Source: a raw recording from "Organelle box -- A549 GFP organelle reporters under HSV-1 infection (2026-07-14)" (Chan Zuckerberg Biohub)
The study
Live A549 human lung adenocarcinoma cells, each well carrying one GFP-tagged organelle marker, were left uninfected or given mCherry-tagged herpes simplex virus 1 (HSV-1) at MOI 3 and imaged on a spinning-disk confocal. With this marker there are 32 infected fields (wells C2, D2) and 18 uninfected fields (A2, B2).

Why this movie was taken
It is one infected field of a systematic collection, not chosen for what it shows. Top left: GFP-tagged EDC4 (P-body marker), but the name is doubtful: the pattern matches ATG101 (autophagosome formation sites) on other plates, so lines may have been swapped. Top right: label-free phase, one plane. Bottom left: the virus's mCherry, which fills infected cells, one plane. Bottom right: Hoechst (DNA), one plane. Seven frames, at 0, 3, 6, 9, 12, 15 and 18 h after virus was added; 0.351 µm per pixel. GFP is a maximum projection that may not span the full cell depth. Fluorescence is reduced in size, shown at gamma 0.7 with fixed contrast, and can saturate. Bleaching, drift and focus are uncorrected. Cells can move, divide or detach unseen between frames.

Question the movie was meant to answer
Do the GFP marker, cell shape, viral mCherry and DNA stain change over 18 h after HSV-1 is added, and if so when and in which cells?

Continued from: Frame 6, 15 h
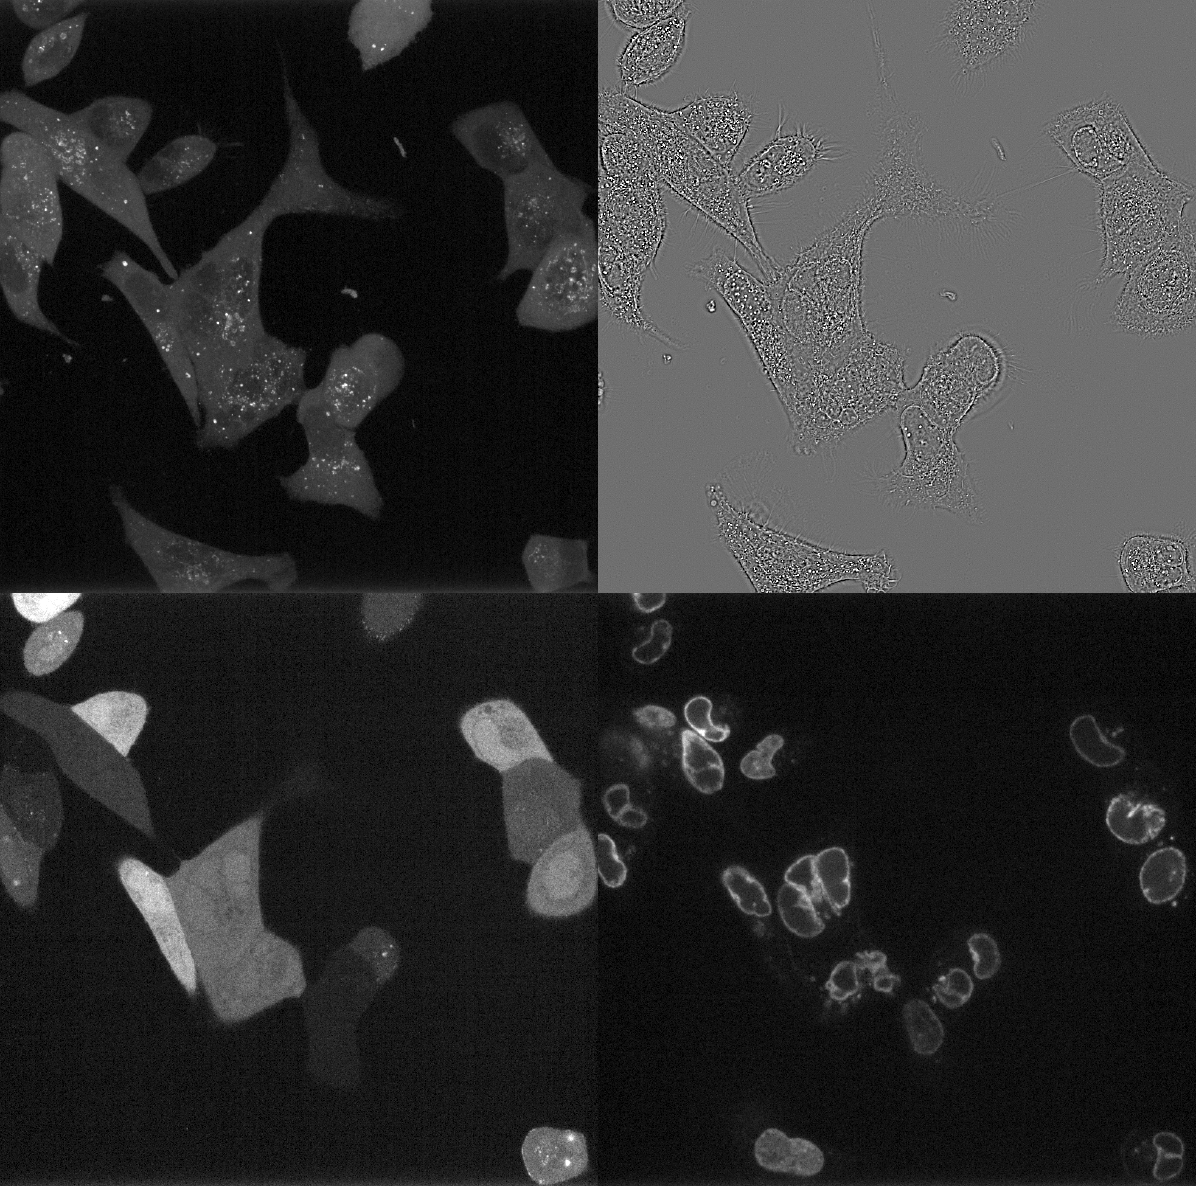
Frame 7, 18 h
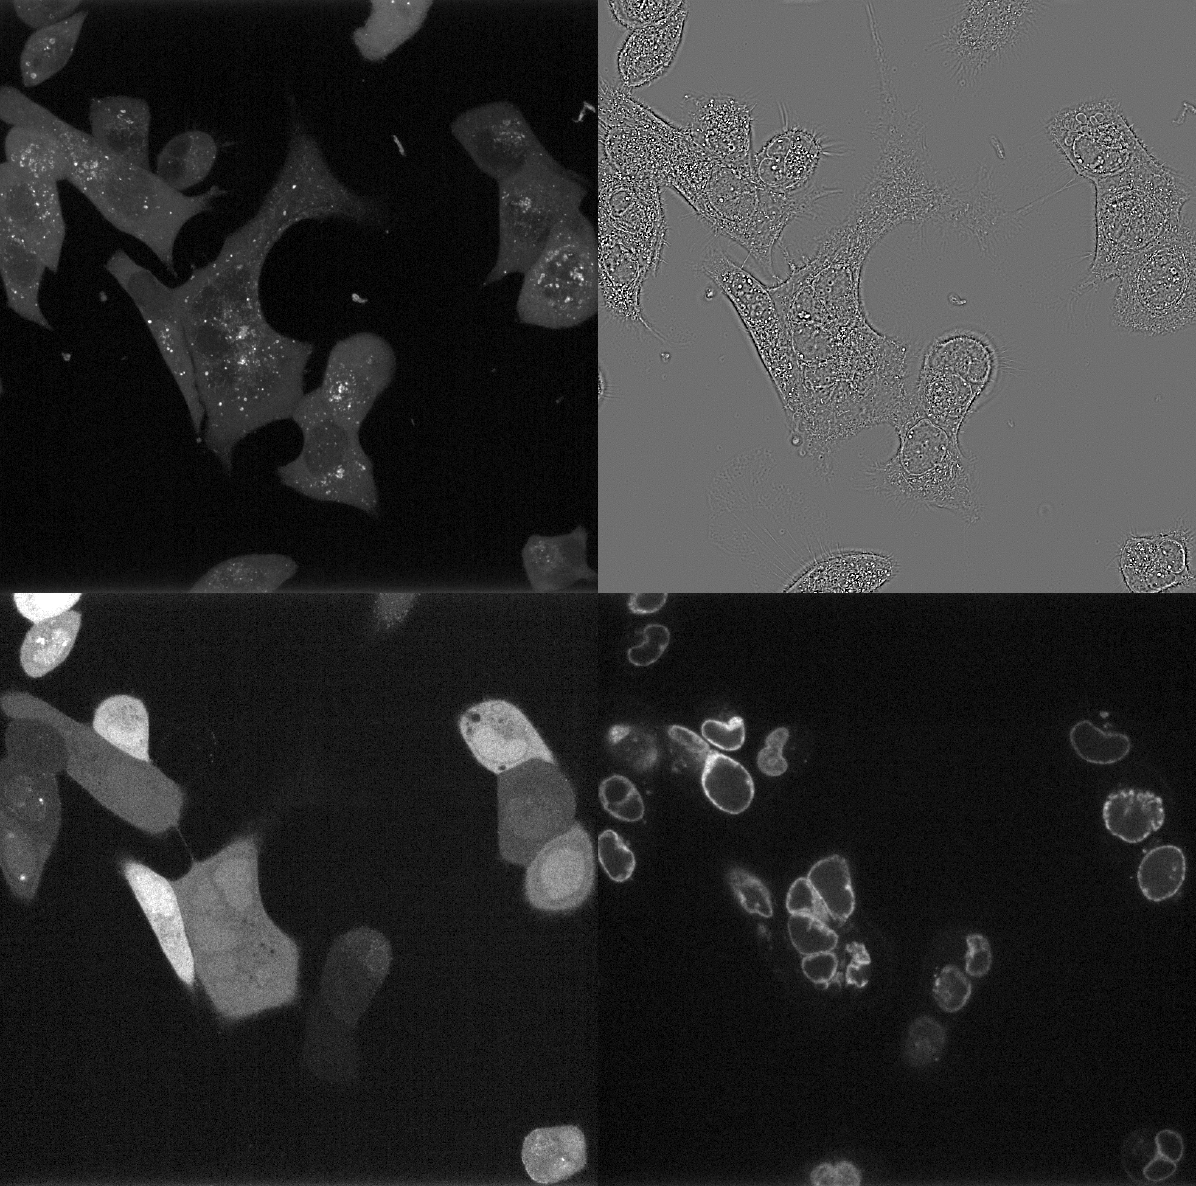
Infection is now late but non-uniform, and no strongly expressing cell has visibly lysed. In the syncytium, the nuclei of the recently joined lobe have drawn up against the older cluster, and GFP puncta from both regions have gathered around them. Such pooling supports fusion, and is probably driven by microtubule motors in the shared cytoplasm. The bright spindle cell remains separate across a sharp boundary.

The long tethered body, with its two nuclei, expresses more mCherry. In its larger nucleus the partition has given way to a nearly complete, wider rim, consistent with replication compartments merging, although a changed focal plane could contribute. In the middle cell on the right, marginal chromatin has become more beaded. The uppermost cell there has more mCherry-excluding vacuoles, probably swollen membrane compartments.

The flat lowest cell has withdrawn its tail and moved largely out of the field, leaving adhesive remnants; the part in view stays mCherry-negative with filled chromatin. A small cell beside the long body has rounded, yet it too remains mCherry-negative with filled chromatin, so neither withdrawal nor rounding alone establishes productive infection. GFP puncta have mainly been redistributed, not eliminated.

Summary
HSV-1 delivers its DNA to the nucleus, where viral genes are expressed in a cascade and replication compartments normally displace host chromatin. At 0 h these A549 cells were spread, mCherry-negative and rich in GFP puncta; some nuclei were already lobed or fragmented. By 3 h several cells had contracted on retraction fibres, and one compacted cell showed mCherry marginally above background. At 6 h mCherry was plain in two rounded cells and evenly through a multinucleate body formed where that cell and two others had lain, probably a syncytium made by viral fusion proteins. By 9 h many cells expressed mCherry, and Hoechst had retreated into rims, crescents and partitions, consistent with replication compartments. A cell beside the syncytium had been replaced by two small bodies with fragmented nuclei, probably by abnormal division. By 12 h a second pair of cells had probably fused, and by 15 h the syncytium had probably absorbed both small bodies, drawing their nuclei in by 18 h. mCherry generally rose at different rates. Some contracted cells spread again. Two cells stayed mCherry-negative with filled chromatin, and no strongly expressing cell visibly lysed.

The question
The movie answers largely, except for the marker. Viral mCherry clearly changes: absent at 0 h, at the detection limit in one cell at 3 h, present in few cells at 6 h, widespread by 9 h and mostly brighter by 15 to 18 h. DNA changes clearly at 9 h and further by 18 h, mainly in mCherry-positive cells; in one cell a rim formed when its reporter was scarcely detectable. The core-to-rim Hoechst ratio fell by about a third, against about a fifth or less in two uninfected fields, where no comparable hollow nuclei appeared. Shape changes from 3 h: the cell-covered part of the field fell from 45% to 28%, and two other infected fields also shrank, whereas it rose from 45% to 76% and from 57% to 81% in the uninfected fields. Net contraction therefore goes with infection, although individual mCherry-negative cells also round or retract. GFP puncta scatter or cluster and nearly vanish in one cell at 12 h, probably without returning there, but persist in strongly expressing cells. Their density per cell area changed little here and fell in uninfected fields, so no consistent infection-specific marker response is shown, and its identity remains uncertain.

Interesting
1. The syncytium probably grew by selective fusion: its mCherry was even across several nuclei, yet a bright spindle cell stayed sharply separate. The first cell to show faint mCherry became part of it. Local differences in viral glycoproteins or receptors could decide who fuses. I am fairly confident of shared cytoplasm, less of each fusion. Membrane labelling, photobleaching across the body and gB blockade would test it.

2. Contraction often preceded detectable mCherry, and one contracted cell showed a chromatin rim with only a trace of reporter, then extended as part of a body with two nuclei. Early effects on adhesion may be reversible and the reporter may lag replication. The order is clear; the contrast with uninfected fields points to the virus, but the mechanism is uncertain. Faster imaging with ICP4, ICP8 and adhesion markers, beside mock-infected cells, would test it.

3. The lowest cell and a small cell beside the long body remained mCherry-negative with filled chromatin while many others expressed virus; the lowest was mostly out of view by 18 h. They may have escaped entry, silenced the genome or been delayed. In fibroblasts, HSV-1 leaves some cells abortively infected and expression varies widely (PMC6570482). Their state is clear, the explanation a guess. Viral-genome FISH with immediate-early protein staining would separate these.

